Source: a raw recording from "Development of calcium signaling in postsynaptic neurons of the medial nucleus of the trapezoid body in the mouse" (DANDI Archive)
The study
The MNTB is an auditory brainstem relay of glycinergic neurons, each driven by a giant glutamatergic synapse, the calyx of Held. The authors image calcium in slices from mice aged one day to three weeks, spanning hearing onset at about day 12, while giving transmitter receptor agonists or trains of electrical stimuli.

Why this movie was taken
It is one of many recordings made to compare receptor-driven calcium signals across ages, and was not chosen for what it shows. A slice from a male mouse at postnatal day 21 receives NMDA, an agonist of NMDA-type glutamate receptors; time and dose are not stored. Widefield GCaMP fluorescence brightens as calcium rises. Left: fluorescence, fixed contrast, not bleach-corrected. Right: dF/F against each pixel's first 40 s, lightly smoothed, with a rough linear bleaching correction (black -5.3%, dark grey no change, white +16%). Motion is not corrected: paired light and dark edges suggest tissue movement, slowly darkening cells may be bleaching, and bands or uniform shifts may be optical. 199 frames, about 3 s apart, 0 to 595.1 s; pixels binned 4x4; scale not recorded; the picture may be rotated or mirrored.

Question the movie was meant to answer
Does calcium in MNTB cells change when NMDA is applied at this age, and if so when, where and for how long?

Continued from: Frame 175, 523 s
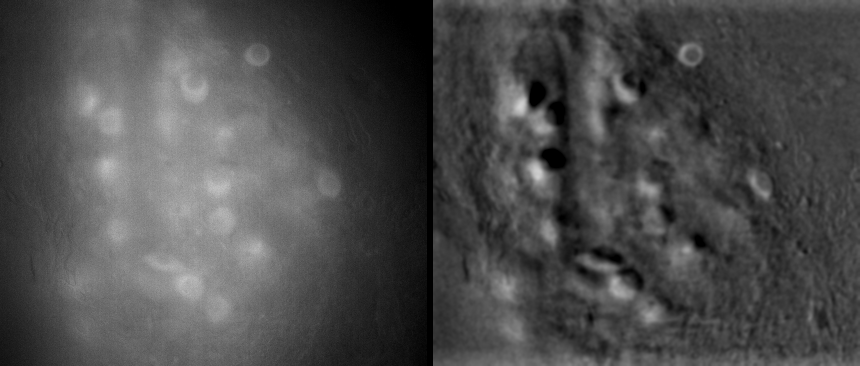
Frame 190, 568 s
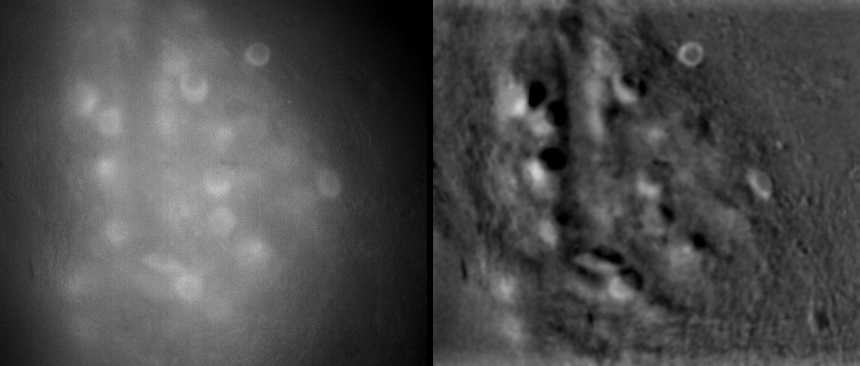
The lowest MNTB soma abruptly loses fluorescence, the clearest change in a nucleus otherwise declining slowly. It is the cell I followed as the flattened lowest responder: it raised calcium from about 245 s, peaked near 270 s and later rounded into a disc. Its signal is steady until about 541 s, falls most steeply between 547 and 556 s and then more slowly. By 568 s it has lost about two fifths of its contrast with the background and sits below its own starting level, leaving a faint disc in raw fluorescence. Its neighbours keep their bodies and rims, so neither tissue drift nor the illumination fault at 559 to 562 s explains the loss.

The responders cleared their calcium over a minute or more, so a fall this fast, and past the starting level, does not look like extrusion catching up. Failure of the membrane after a prolonged calcium load, with GCaMP leaking out, would explain it better. A quick local shift out of focus remains possible, and this movie reports neither membrane integrity nor death.

Elsewhere the last clear responder, the soma below the mid-nucleus responder and the rounded lower soma slip a little below their starting contrast, and no new cell is recruited.

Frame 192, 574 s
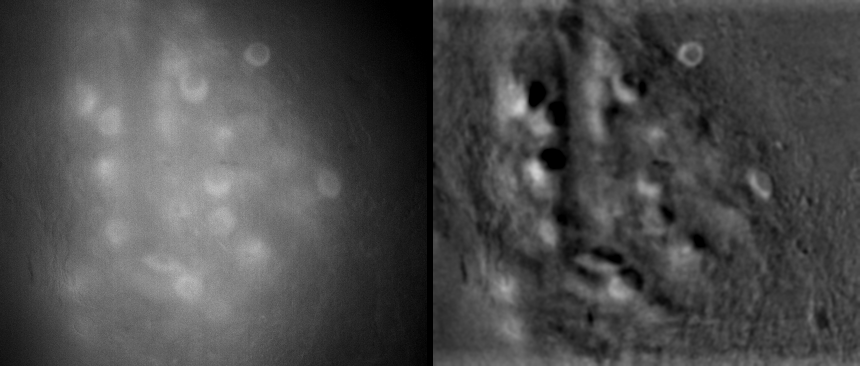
The MNTB neurons show almost no calcium change over these six seconds: no cell is recruited, and no earlier responder rises again. The lowest soma that began losing its fluorescence near 541 s dims slightly further and does not recover by 574 s, so its loss was not a brief dip. A cell that had merely cleared its calcium would be expected to settle near its starting level; continued dimming below that level fits indicator still leaking out through a failed membrane somewhat better, though slow defocus would look similar. No neighbour has followed it, so whatever happened remains confined to that cell.

The mid-nucleus soma keeps its weak residual signal, and the lower pair keeps its paired rims, so the tissue is nearly still. The blurred soma and diffuse patches beside the lower group are unchanged. The dark bands at 571 s are another illumination fault, gone by 574 s.

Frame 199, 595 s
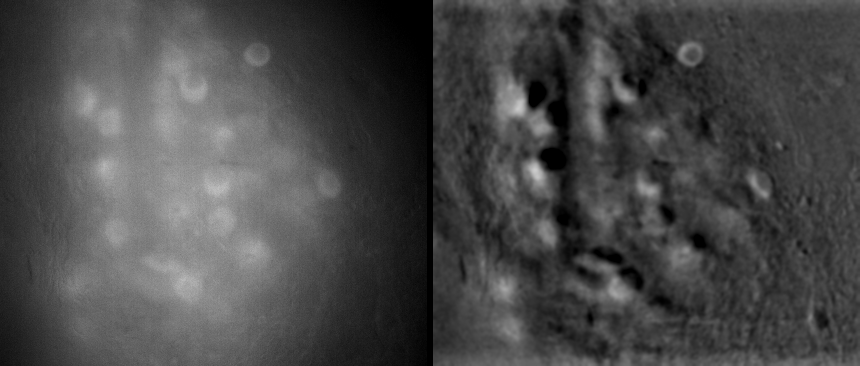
The MNTB neurons end the recording without a new calcium response: from 574 to 595 s no cell is recruited and none rises again. The lowest soma goes on dimming slowly and by 595 s keeps only about half of its starting contrast, well under half of what it had before the loss. The mid-nucleus soma, the upper-border ring and the blurred soma beside the lower group hold small residues, which could be residual entry or a changed focus.

Over the whole movie, one soma rose by about 3% from 45 s, and a haze across the nucleus grew from about 50 s to a peak near 175 s and then sank. From about 105 s a subset of somata raised calcium, some together at 135 s and the rest in turn until the last one peaked near 330 s. Each stayed above half its height for roughly 75 to 170 s, with raw fluorescence up by about 6 to 13%. That suggests that NMDA receptor-driven entry survives in some cells at day 21, shaped by each cell's receptors, excitability and agonist access. Without an application time or an antagonist, the cause cannot be established.

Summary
Each MNTB principal neuron is driven by its own calyx of Held and passes inhibition to other auditory nuclei. Bath NMDA bypasses that synapse. Calcium can enter through NMDA receptors once depolarisation relieves their magnesium block, and voltage-gated channels or stores may add to it.

The brightest soma rose first, by about 3% from 45 s to a peak at 75-84 s. A haze across the nucleus followed, growing to about 7% above outside tissue by 175 s. The soma above the brightest one climbed from about 105 s. At 135 s the upper central, far-edge and upper-border somata jumped together, the last only briefly before its main rise at 153-165 s. The mid-nucleus soma peaked near 201 s, the one below it and several lower cells between 250 and 275 s, and further cells until about 330 s. Early responders faded as later ones rose, as if extrusion overtook entry cell by cell.

The lowest soma, a responder that had rounded into a disc, lost much of its fluorescence from 541 s.

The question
The movie answers mostly. Calcium probably does change. Followed through the drift, a subset of somata brightens in raw fluorescence by about 6-13% in total, 4-7% more than their surroundings in most. Each stays above half-height for roughly 75-170 s. The frames at 132-138 s and 171 s are the strongest evidence; by 307 s the response has shifted to lower cells. The neuropil and out-of-focus cells also rise, earliest in the upper nucleus.

Most somata are back near their starting contrast with the tissue by about 510 s; a few keep a small steady excess. Paired light and dark edges that dominate the later map are displacement, not calcium. Without an application time or an antagonist, NMDA cannot be proven as the cause. Two other day-21 recordings with NMDA show no shared rise and only two of about thirty tracked somata brightening in each, whereas a day-8 recording shows a strong shared rise, so this slice is not typical of every slice at its age.

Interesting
Staggered and synchronous responses. Most somata respond up to minutes apart, broadly from upper to lower nucleus, yet three scattered ones jump within a few seconds at 135 s. Slow agonist access could set the order, and a burst of firing or a shared input the jump. I am confident of the timing, not its cause. Local NMDA puffs, tetrodotoxin, depth-resolved imaging and magnesium-free solution would help separate these.

Possible swelling. The soma above the brightest one widens by about 15% between 165 and 376 s, after its calcium rise, with equally sharp edges; others widen by 10-20%. In the two other day-21 recordings somata widen by about 7-10%, so some of this is drift or focus. The lowest and upper-border somata sharpen as they change shape, which favours refocusing there. Confidence is low. Volume imaging with a calcium-insensitive dye and vehicle controls would test it.

A soma lost. The lowest soma falls below its own starting level within about 15 s and keeps dimming, favouring indicator loss over calcium recovery. A soma in another day-21 slice lost its fluorescence within the first minute, so such losses need not follow a visible calcium response. Confidence is moderate for the loss and low for cell death. Propidium iodide with a second, calcium-insensitive fluorophore would test it.

